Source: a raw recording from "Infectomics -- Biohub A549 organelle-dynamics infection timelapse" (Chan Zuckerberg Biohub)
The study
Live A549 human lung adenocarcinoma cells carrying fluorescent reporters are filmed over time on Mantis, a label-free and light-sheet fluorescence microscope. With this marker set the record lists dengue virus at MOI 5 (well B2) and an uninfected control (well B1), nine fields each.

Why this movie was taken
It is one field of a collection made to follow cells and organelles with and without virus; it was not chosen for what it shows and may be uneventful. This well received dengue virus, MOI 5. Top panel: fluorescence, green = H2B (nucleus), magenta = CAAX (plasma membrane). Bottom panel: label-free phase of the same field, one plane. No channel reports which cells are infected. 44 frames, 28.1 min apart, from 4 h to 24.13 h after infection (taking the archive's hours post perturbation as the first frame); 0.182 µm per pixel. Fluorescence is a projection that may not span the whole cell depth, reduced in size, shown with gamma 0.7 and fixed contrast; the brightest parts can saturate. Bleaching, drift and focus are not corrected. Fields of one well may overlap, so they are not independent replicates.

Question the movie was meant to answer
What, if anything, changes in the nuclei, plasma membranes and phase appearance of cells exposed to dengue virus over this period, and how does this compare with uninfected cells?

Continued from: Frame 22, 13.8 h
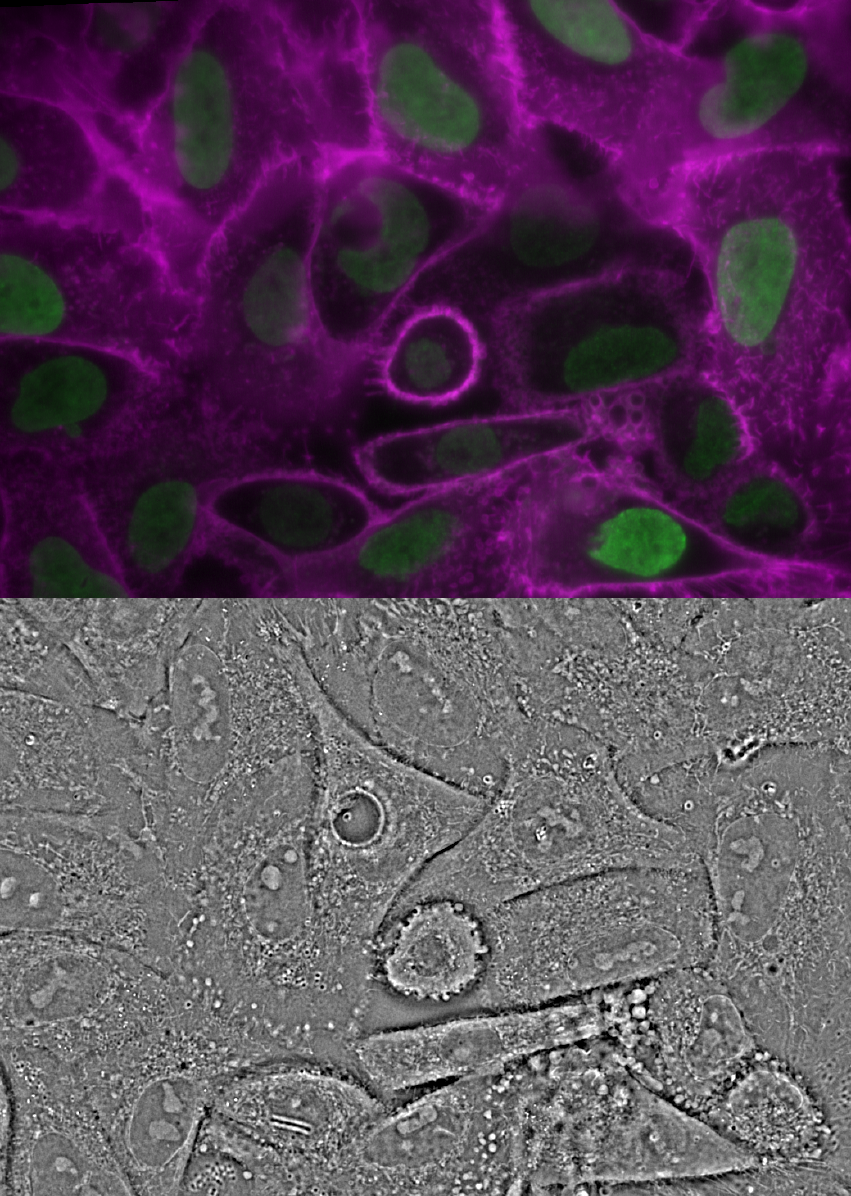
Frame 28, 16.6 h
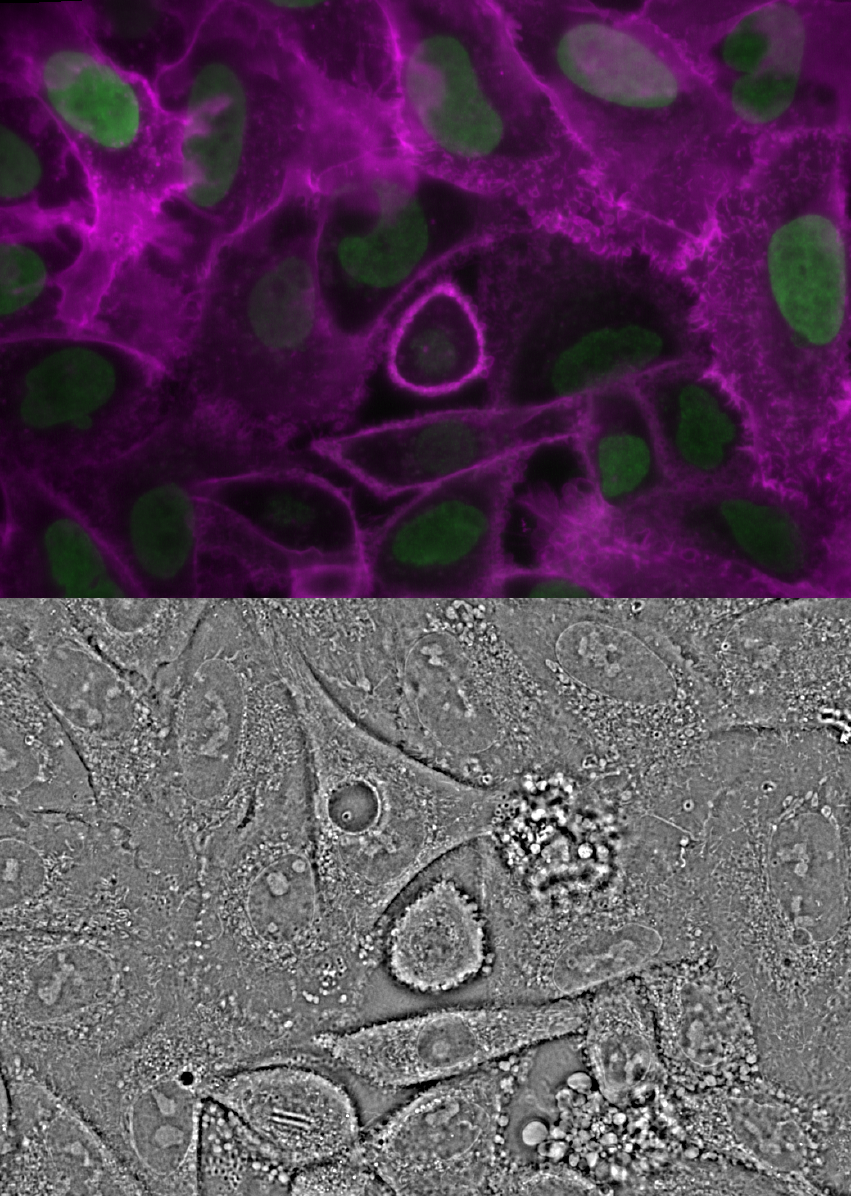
Two interphase cells collapse abruptly between 16.2 and 16.6 h: the cell between the vacuole-bearing cell and the oblong-nucleus cell, and the bright-H2B cell that crawled in from the free edge. Phase shows each replaced by a heap of bleb-like bodies, and their nuclei leave the focal plane. Such blebbing suggests apoptosis, driven by caspase-activated cortical contraction, rather than mitotic rounding, though condensed chromatin is not seen. The oblong-nucleus cell and a ruffled, CAAX-rich margin now border the first vacated space, probably respreading as the corpse lifts.

The oval-nucleus cell most likely survived its mitosis. A smooth CAAX-bound cell appears in its place by 14.3 h and shows one small, decondensed H2B nucleus by 14.8 h. The blebs were therefore probably the unstable cortex of mitotic exit. The nucleus is small enough to be that of one daughter, with a sister unseen at another depth, but slippage without division, or a neighbour moving in, is not excluded.

The other division's daughters persist in interphase, and the compact cell stays rounded, drawn to a point on one side. Dengue can induce apoptosis, but two deaths in cells of unknown infection status cannot be attributed to it here.

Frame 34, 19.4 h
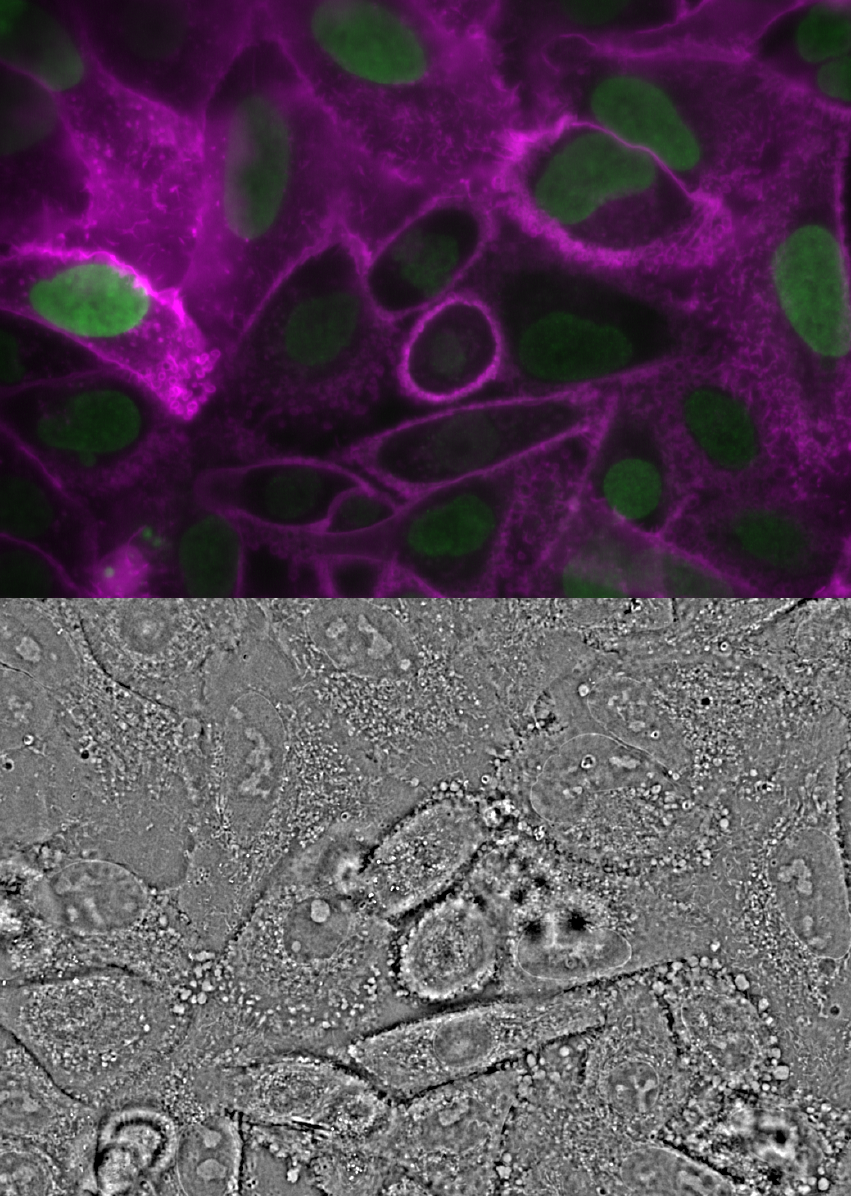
The vacuole-bearing cell enters mitosis despite its bent nucleus. The round body is still present at 17.6 h, when H2B turns coarse; by 18.0 h the cell is a sphere with condensed chromosomes, tethered by CAAX-labelled retraction fibres. By 19.4 h it has elongated around a single decondensing nucleus. Anaphase is not seen. The body is no longer recognisable inside the cell, and an out-of-focus mass lies beside it from 18.9 h. That could be a sister cell above the plane or expelled material; mitotic slippage is also possible.

A different cell, the dim-H2B one beside the spindle-shaped cell, also rounds by 17.1 h and is two unequal CAAX-bound cells by 17.6 h. Both then show an H2B nucleus, so it divided. The small-nucleus cell that came through the earlier mitosis stays in interphase.

The corpse beside the vacuole-bearing cell contains a compact H2B speck at 17.1 h and then lifts out of focus. The cell with the large oval nucleus crawls toward that space behind a ruffled, CAAX-rich rim, its nucleus bending into a bean by 17.6 h. At the sheet's opposite border another cell dies between 17.1 and 17.6 h, leaving blebs with bright H2B fragments, the strongest sign of apoptosis so far. A second very bright-H2B cell, newly arrived from that side, migrates behind a blebbing front. Deaths accumulate while mitosis continues.

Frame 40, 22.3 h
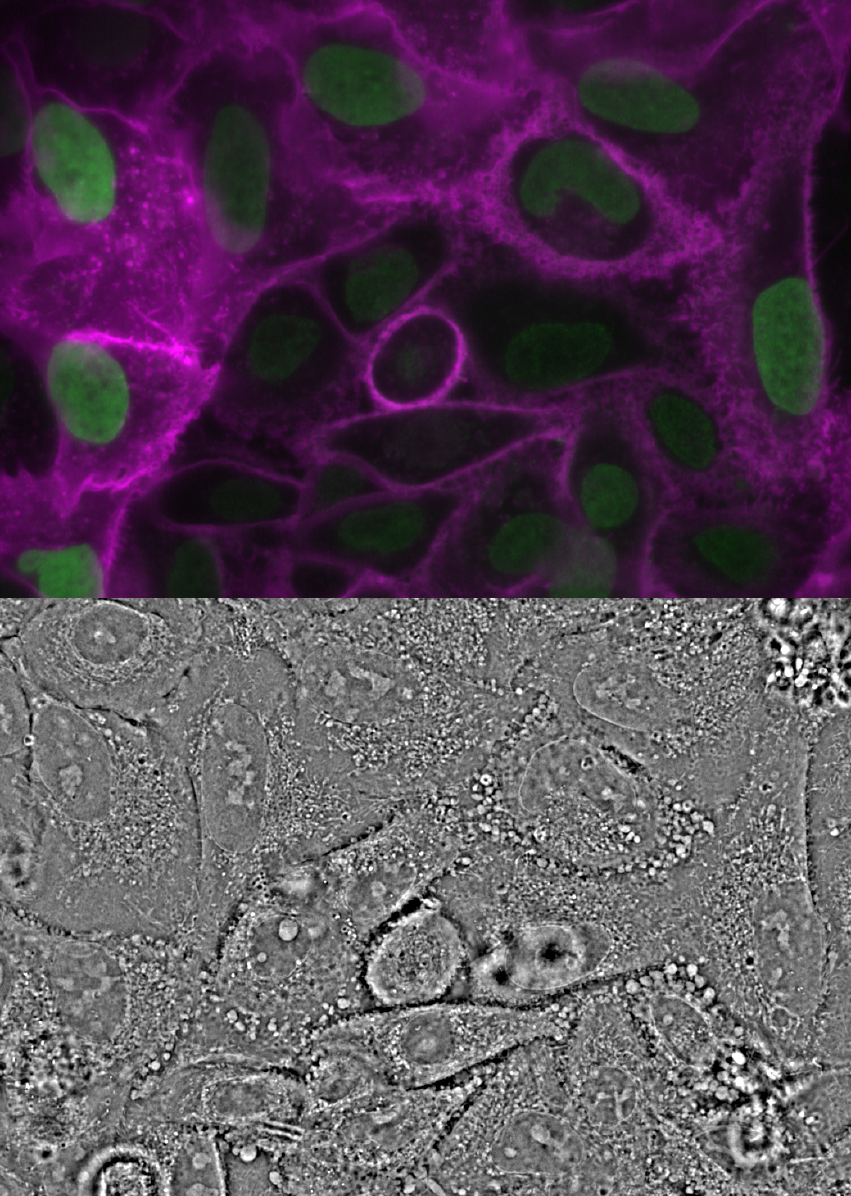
Two more cells die as their neighbours go on spreading. The paired-nucleus cell at the sheet's border away from the free edge is intact at 19.9 h. At 20.4 h it is a blebbed mass, and at 20.9 h it holds a condensed H2B bead, so apoptosis is likely. On the opposite side, the dim cell with a budded nucleus, flat and alive until 20.9 h, gives way by 21.3 h to a granular, blebbed heap and its nucleus disappears. That is probably another death, though a corpse settling over the cell would look similar.

The very bright-H2B cell turns from crawling to spreading. Its blebbing tip broadens by 21.3 h into a fan of blebs and ruffles, then a smoother lamella, while its nucleus swings upright; a shift toward actin-driven ruffling is likely. Another CAAX-rich cell moves in where the H2B fragments disappeared.

The formerly vacuole-bearing cell flattens into an angular, single-nucleus cell with nucleoli again; no sister is recognisable. The compact cell stays round.

The bean-shaped nucleus deepens into a crescent. A CAAX-bright spot sits in the cytoplasm it faces from 19.9 h, as expected for pericentriolar recycling membrane, so centrosome and Golgi could lie there. A viral cause remains possible, since flaviviruses gather ER into perinuclear replication compartments that with Zika increase from about 16 h and also form with dengue [PMC10754076].

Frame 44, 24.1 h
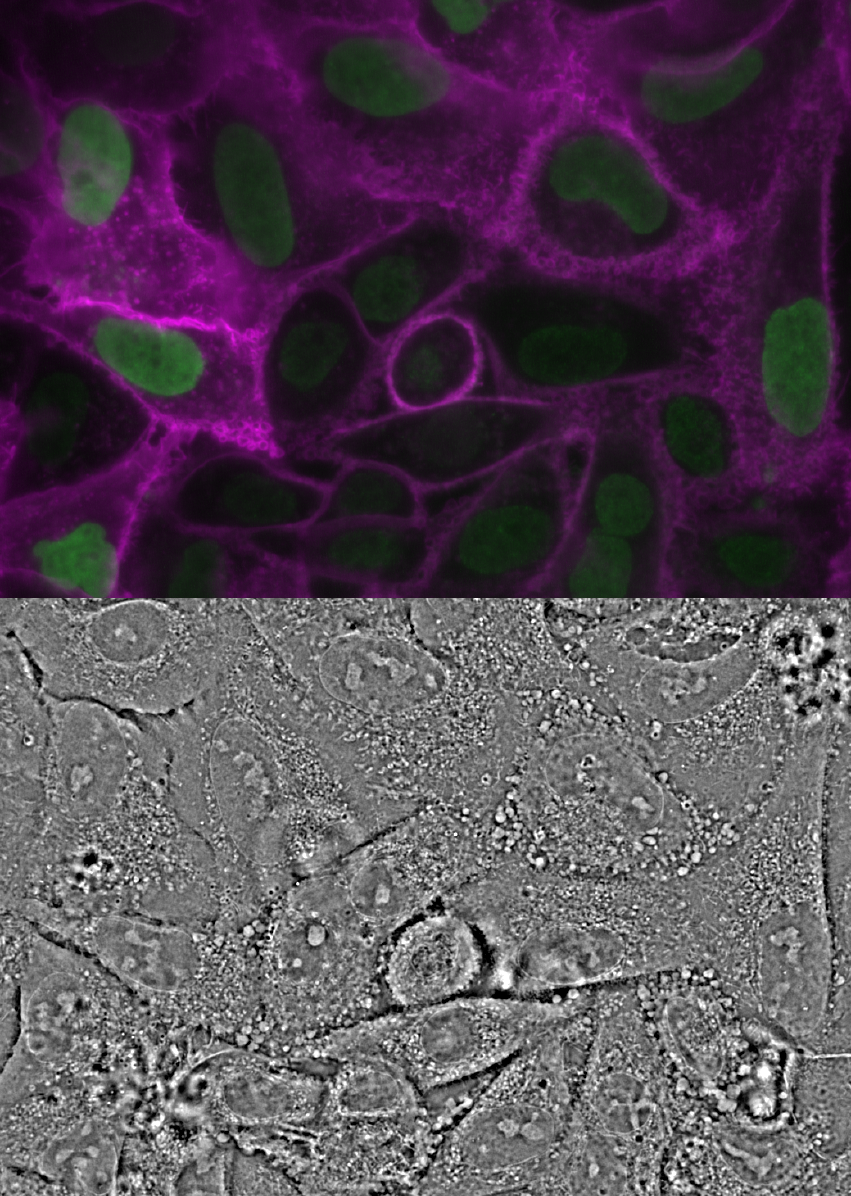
The spread, very bright-H2B cell loses its fan by 23.7 h. Its lower margin draws in, its nucleus swings from upright to nearly horizontal, and a dim-CAAX neighbour takes up space behind it. Contraction and neighbour crowding probably turn the nucleus. CAAX-ringed beads at its leading corner fit small blebs or vesicles. From 22.7 h a heap of blebs also lies between it and the unequal daughters, probably remains of the budded-nucleus cell shifting as living cells crawl beneath. The punctate cell above it withdraws from the oval-nucleus cell, leaving fine fibres, so sheet tension remains dynamic.

Farther inward, the crescent nucleus turns and opens into a shallower kidney shape. At 22.7 h a CAAX-bright spot still lies in its hollow. This weakens the idea of a steadily expanding viral replication compartment, though it does not exclude infection; a centrosome and organelle cluster shifting with the nucleus would also fit.

A granular mass now overlies the punctate cell, with faint specks in the H2B channel, possibly settling or engulfed apoptotic debris. The compact cell stays round, and no new mitosis or clear new death appears. By 24.1 h most cells keep intact membranes and nucleoli. Three uninfected fields show no corpses persisting like these, so dengue may contribute, but with one well per condition and no infection label it is not proven.

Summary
These A549 cells form a motile epithelial sheet in which cortical tension, adhesion turnover and crawling continually redistribute cells. A small-nucleus pair, joined at 4.0 h, separated by 5.9 h. One partner stayed elongated; the other rounded, respread by 8.7 h, became triangular by 11.0 h and was round again from 13.8 h, always in interphase. Interphase nuclei turned and changed shape.

A lobed-nucleus cell divided at 12.4–12.9 h. A neighbour spent about two hours in mitosis, blebbed, and was probably the small-nucleus cell that reappeared by 14.8 h. A different, dim-H2B cell divided unequally at 17.1–17.6 h. The vacuole-bearing cell was in mitosis by 18.0 h but left one recognisable nucleus. Two interphase cells collapsed into blebbed masses at 16.2–16.6 h, a third left bright H2B fragments by 17.6 h, a paired-nucleus cell became a blebbed mass with a condensed H2B bead at 19.9–20.9 h, and a budded-nucleus cell probably died by 21.3 h. Neighbours crawled into vacated space. By 24.1 h most cells kept intact membranes and nucleoli.

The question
The clearest change is cell death in phase: blebbed corpses appear from 16.6 h, and the area of rough, high-contrast texture rises about tenfold, from roughly 100 to 1,050 µm² by 22.7 h. Two other dengue fields of the well also gain corpses and such texture (about 20–170 to 360–520 µm²). Three uninfected fields end at about 190–330 µm², from 160–250, and no corpse was seen to persist in the frames examined; heaps near the field edges there were brief, and one was followed by a spread cell. Late apoptosis is therefore more evident with dengue, but each condition is one well, its fields are not independent, local density differs, and infected cells are unmarked, so causation is not shown.

Little else separates the conditions. H2B and CAAX dim steeply in uninfected fields too, which points to bleaching, and divisions, membrane ruffling, rounded interphase cells and irregular nuclei occur there as well. No sheet-wide nuclear or plasma-membrane change specific to dengue appears.

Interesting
1. The vacuole-bearing cell kept a round body against its nucleus from 4.0 h to 17.6 h, its dark core widening from about 6 to 8 µm, then entered mitosis. A crescent host nucleus around a large vacuole is typical of entosis, which can block cytokinesis [PMC10907354]. The persistence and widening are clear; the identity and effect are uncertain, as no H2B nucleus was distinguished inside the body. LAMP1 and dead-cell labels, three-dimensional imaging and DNA content would test this.

2. The compact cell stayed round for about ten hours with an interphase nucleus and neither divided nor visibly died, while its probable sister remained elongated. Similar compact interphase cells persist in uninfected fields, so dengue is not needed to explain it. The shape difference is certain, the sister relationship moderately so. Paxillin and FUCCI reporters with NS3 staining would separate loss of adhesion, cell-cycle exit and infection.

3. The large oval nucleus bent into a bean by 17.6 h as its cell crawled toward a dead neighbour's space, became a crescent by 22.3 h and partly reopened by 24.1 h. A CAAX-bright spot in the hollow at 19.9–22.7 h suggests pericentriolar membrane, so repositioned centrosome and Golgi are at least as likely as a dengue replication compartment; confidence in a viral cause is low. Double-stranded RNA, NS3, Golgi and centrosome staining, with matched controls, would distinguish them.

